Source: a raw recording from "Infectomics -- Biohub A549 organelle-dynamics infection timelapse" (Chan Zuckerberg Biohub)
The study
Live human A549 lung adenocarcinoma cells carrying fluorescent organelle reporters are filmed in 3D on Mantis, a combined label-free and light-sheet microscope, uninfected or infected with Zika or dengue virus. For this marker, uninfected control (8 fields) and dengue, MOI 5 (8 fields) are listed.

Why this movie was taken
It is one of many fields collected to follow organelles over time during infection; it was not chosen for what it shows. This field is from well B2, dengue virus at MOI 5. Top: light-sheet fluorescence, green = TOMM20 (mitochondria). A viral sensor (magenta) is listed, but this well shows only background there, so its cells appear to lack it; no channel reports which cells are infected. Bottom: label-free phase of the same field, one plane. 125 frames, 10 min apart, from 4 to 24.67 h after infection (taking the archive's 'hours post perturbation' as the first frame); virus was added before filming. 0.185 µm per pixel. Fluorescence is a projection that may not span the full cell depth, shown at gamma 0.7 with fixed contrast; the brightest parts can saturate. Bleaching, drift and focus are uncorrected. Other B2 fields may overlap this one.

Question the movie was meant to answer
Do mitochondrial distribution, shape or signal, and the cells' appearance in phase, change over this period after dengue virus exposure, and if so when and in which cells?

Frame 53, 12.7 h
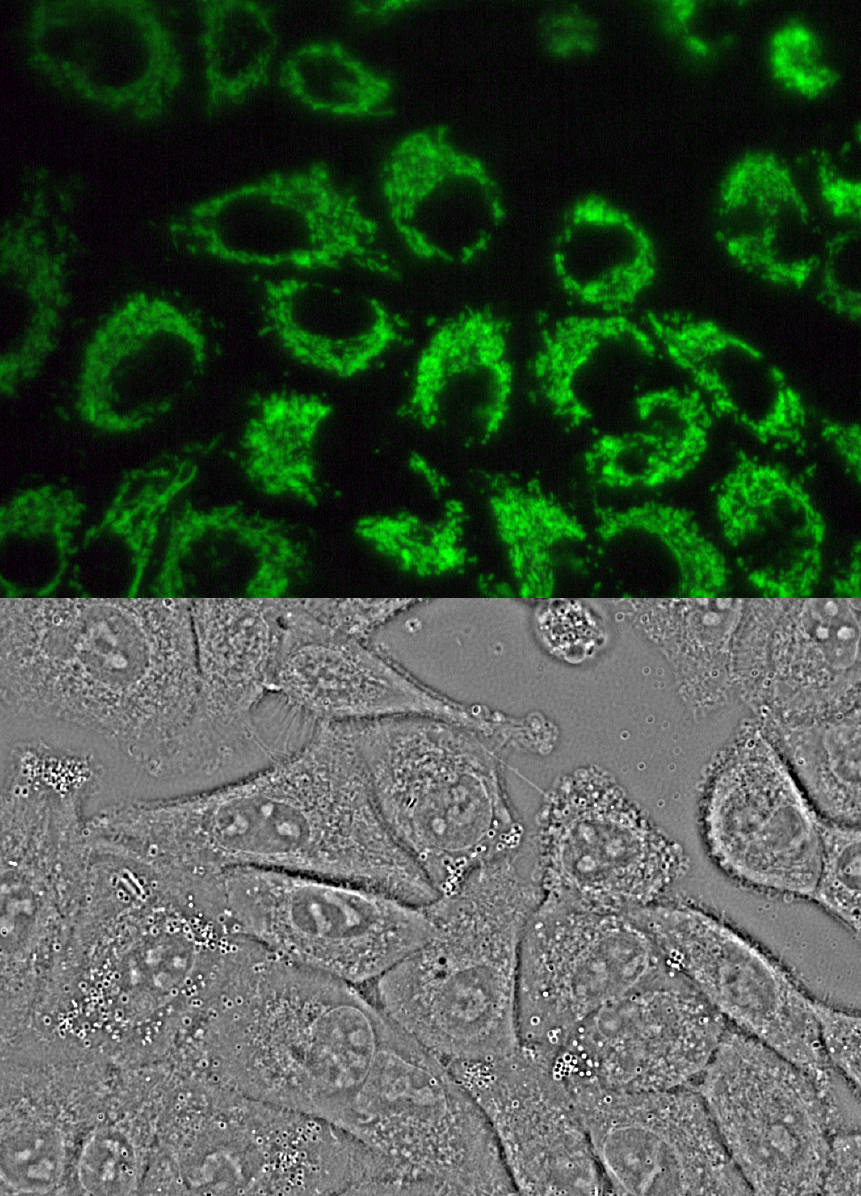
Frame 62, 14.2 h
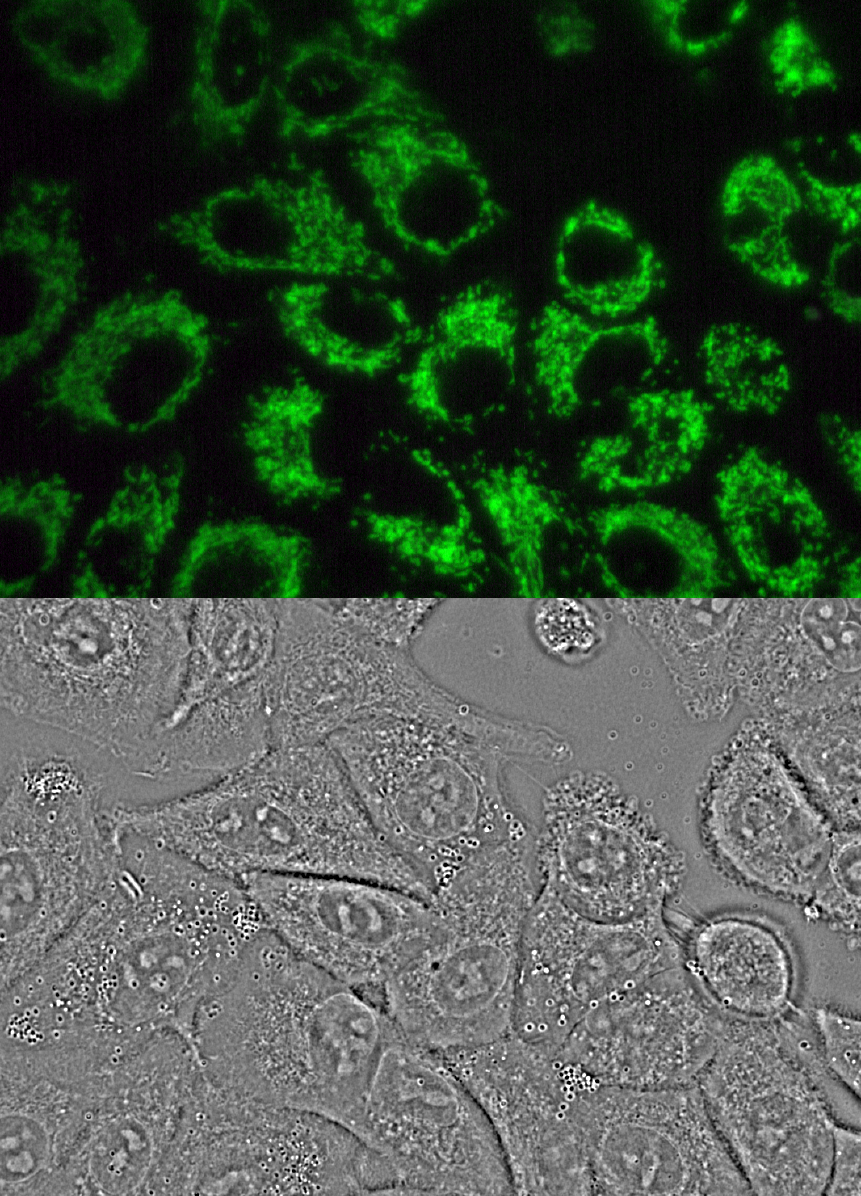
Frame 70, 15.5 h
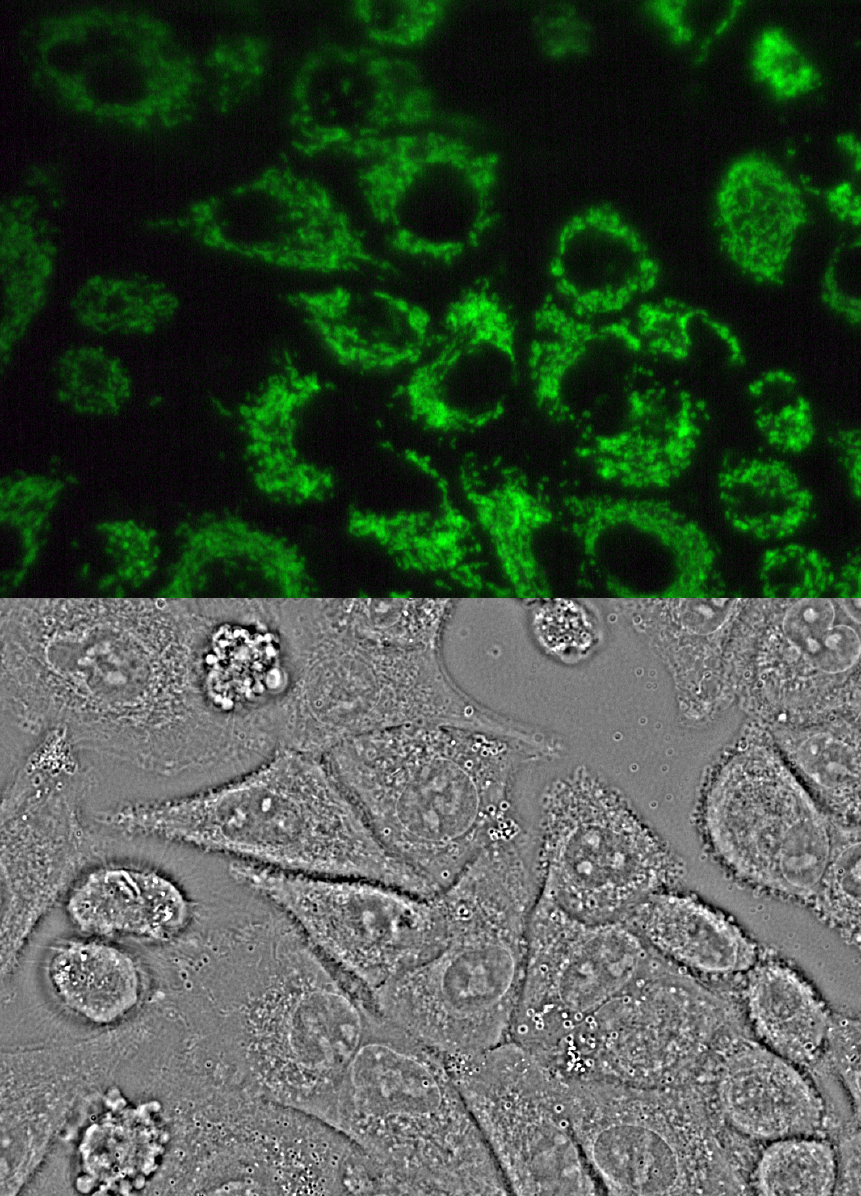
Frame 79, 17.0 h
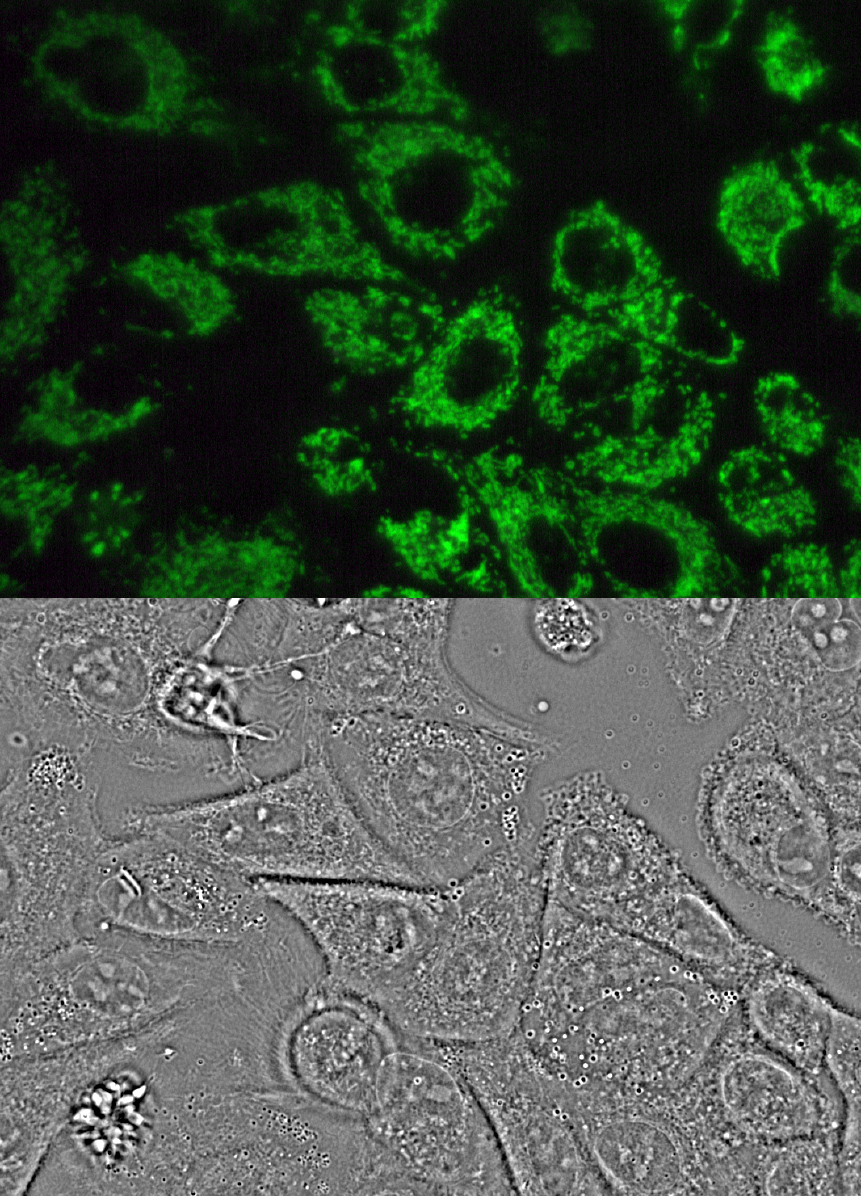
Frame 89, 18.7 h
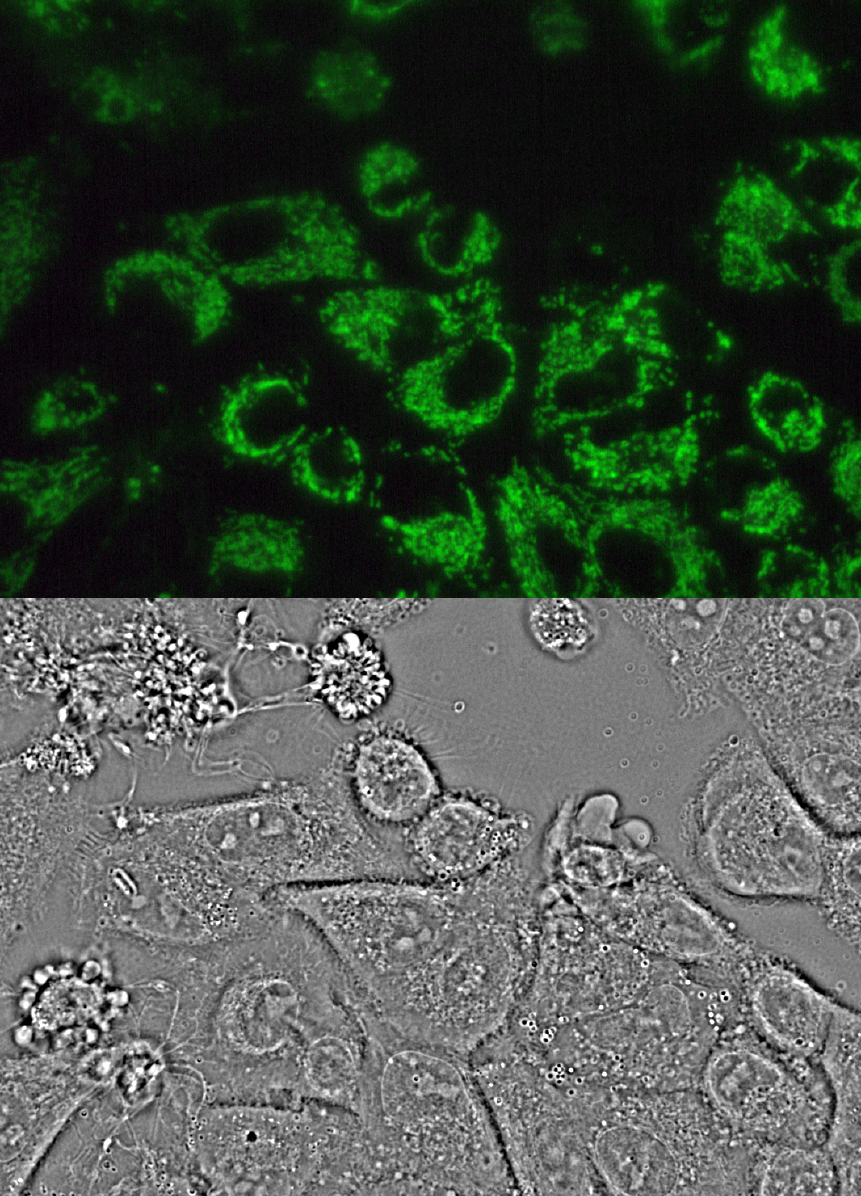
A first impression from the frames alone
Sister cells share their fate, and the delays to collapse look similar in two families. Seen: both 12.2 h daughters collapse, about 2.5 h and 5 h after division. Both 15.5 h daughters collapse, about 3 h and 6 h after division. Both 14.5 h daughters instead form large vacuoles, about 6 to 8 h after division. Daughters of the 4.8, 15.0 and 18.2 h divisions show no such collapse. Established: sisters inherit similar protein levels and can die with correlated timing, and they can also share inherited virus or replication complexes. Inference: the state that decides fate may be set in the mother before cleavage. Sisters also sit together, so shared location is a rival explanation, and the families are few.

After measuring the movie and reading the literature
Sister cells sharing fate: seen, but not proven
In one field of cells exposed to dengue virus, sister cells met the same fate (both damaged or both spared) in 6 of 8 pairs, which chance alone could give (P = 0.18) because so many cells there die.

The claim's key test does not come out: sisters agree on being affected or spared in 6 of 8 pairs, and shuffling gives this or better 18% of the time. Infection status, which the inheritance idea needs, cannot be read in this well.

The events themselves are real. In phase, both daughters of the 12.2 h division round up and bleb, 2.5 and 5 h after cleavage; both daughters of the 15.5 h division do so at about 3 and 6 h; both daughters of the 14.5 h division instead fill with large vacuoles at about 6 and 8 h. Late in the film rough, collapsed texture covers 7.5-9.8% of the three B2 fields and 4.5% of the C2 field, against 1.9% of the one control field, where many cells divide without a wave of collapse.

Two families were left out, and both split. A cell dividing at 17.3 h makes one large and one small daughter; the small one vacuolates at about 20.5 h while its sister, in contact, does not for the remaining 4 h. Two cells joined by a thin bridge in the first frames, probably sisters, also part ways: one collapses at 18.7 h, the other divides and its daughters survive. Without these two pairs the agreement looked unlikely by chance (P = 0.022). Affected sisters are no better timed than affected neighbours (median gaps 2.5 and 2.7 h).

One measurement leans the other way. Non-sister pairs within 42 µm agree in only 10 of 27 cases, though within 30 µm in 6 of 10, close to sisters. The three doubly affected pairs also match in mode. A partial sister effect therefore stays open.

In the other dengue fields 4 of 7 pairs agree, provisionally: lineages there are by eye, and the enlarged views were not returned. Pooled, 10 of 15 agree (P = 0.15).

A partial effect would be unsurprising. In A549 cells under yessotoxin, sisters tend to die in the same mode (PMC6039982), and in colon cancer cells under cisplatin, sisters share fate beyond what distance explains (PMC6299096). The record says nothing on lineage, and I found no flavivirus version in print. What is seen is timing and form of damage in eight pairs of one field; the cause is untested. A fair test needs dozens of full lineages, including split and cut-off ones, compared with equally close non-sisters of similar age, with a sensor to say which mothers were infected.

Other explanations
1. Inherited state, viral or cellular, as a partial tendency (about 30%). For: 6 of 8 pairs; matching mode in 3 of 3 doubly affected pairs; lower agreement of non-sisters within 42 µm (10 of 27); precedent in A549 cells under a toxin. Against: at least one clear pair splits (17.3 h); P = 0.18; agreement of non-sisters within 30 µm is 6 of 10, close to sisters.
2. Shared location or local virus dose (about 10%). For: affected sisters are 21-28 µm apart and non-sisters within 30 µm agree 6 of 10. Against: agreement falls to 10 of 27 within 42 µm; the 17.3 h pair is in contact yet splits; the upper 15.0 h daughter is intact about 13 µm from a vacuolated cell.
3. Division itself triggers death (about 3%). Against: delays run from 2.5 to 8 h here and about 11 h in B2_000000; control divisions are not followed by collapse.
4. Imaging artefact or phototoxicity (about 2%): the control is filmed alike and lacks the wave.
The matching delays (2.5/5 h and 3/6 h) are two families and cannot be tested.

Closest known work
Nearest opened: PMC6039982, A549 cells tracked for 94 h with yessotoxin. Same: cell line, lineage tracking by time-lapse, sisters tend to die by the same mode (Table 1 at 200 nM: 12 both apoptotic-like, 11 both necrotic-like, 2 mixed), and a mother's vacuoles can pass to daughters. Differs: toxin, not virus; far more pairs.
PMC6299096 (opened): colon cancer cells with cisplatin; sister death times correlate (rho about 0.64, 93 pairs), and unrelated cells at similar distances match less. Differs: drug, cell line.
PMC5785974 (search opening only): mitochondrial content predicts fate and time to death under TRAIL in HeLa cells.
PMC9640912 (search opening only): live single-cell ER reporter of dengue infection; the opening says nothing about sisters.
What is left as new: only the setting, dengue-exposed cells, and there the effect is not established. No paper on sister concordance of death after a flavivirus was found, searching titles and abstracts.

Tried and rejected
Tests the claim needs. (a) Sister agreement against chance: run, not significant. (b) Distance-matched non-sisters: run on few cells, mixed; not matched for age. (c) Infection status of mothers: cannot be run in B2, which has no working sensor. In C2 only mean magenta near two cells was measured, which shows cell loss but not infection. (d) Full lineages in the other fields: not completed, crops returned no pictures.
Automatic collapse detection also finds bright granules and edge cells and flags 11 events in the control, only 1 after 17 h (20, 20, 15 and 10 after 17 h in main, B2_000000, B2_000001, C2); used for field-level comparison only.
Could the data processing produce it? The phase is one plane, so small vacuoles out of focus could be missed, which matters for calling the 17.3 h sister spared. Projection, gamma and bleaching affect the fluorescence, not used to call fates. No averaging over time is involved, but the film ends at 24.7 h, so late events are cut off, and cells at the edge are lost.

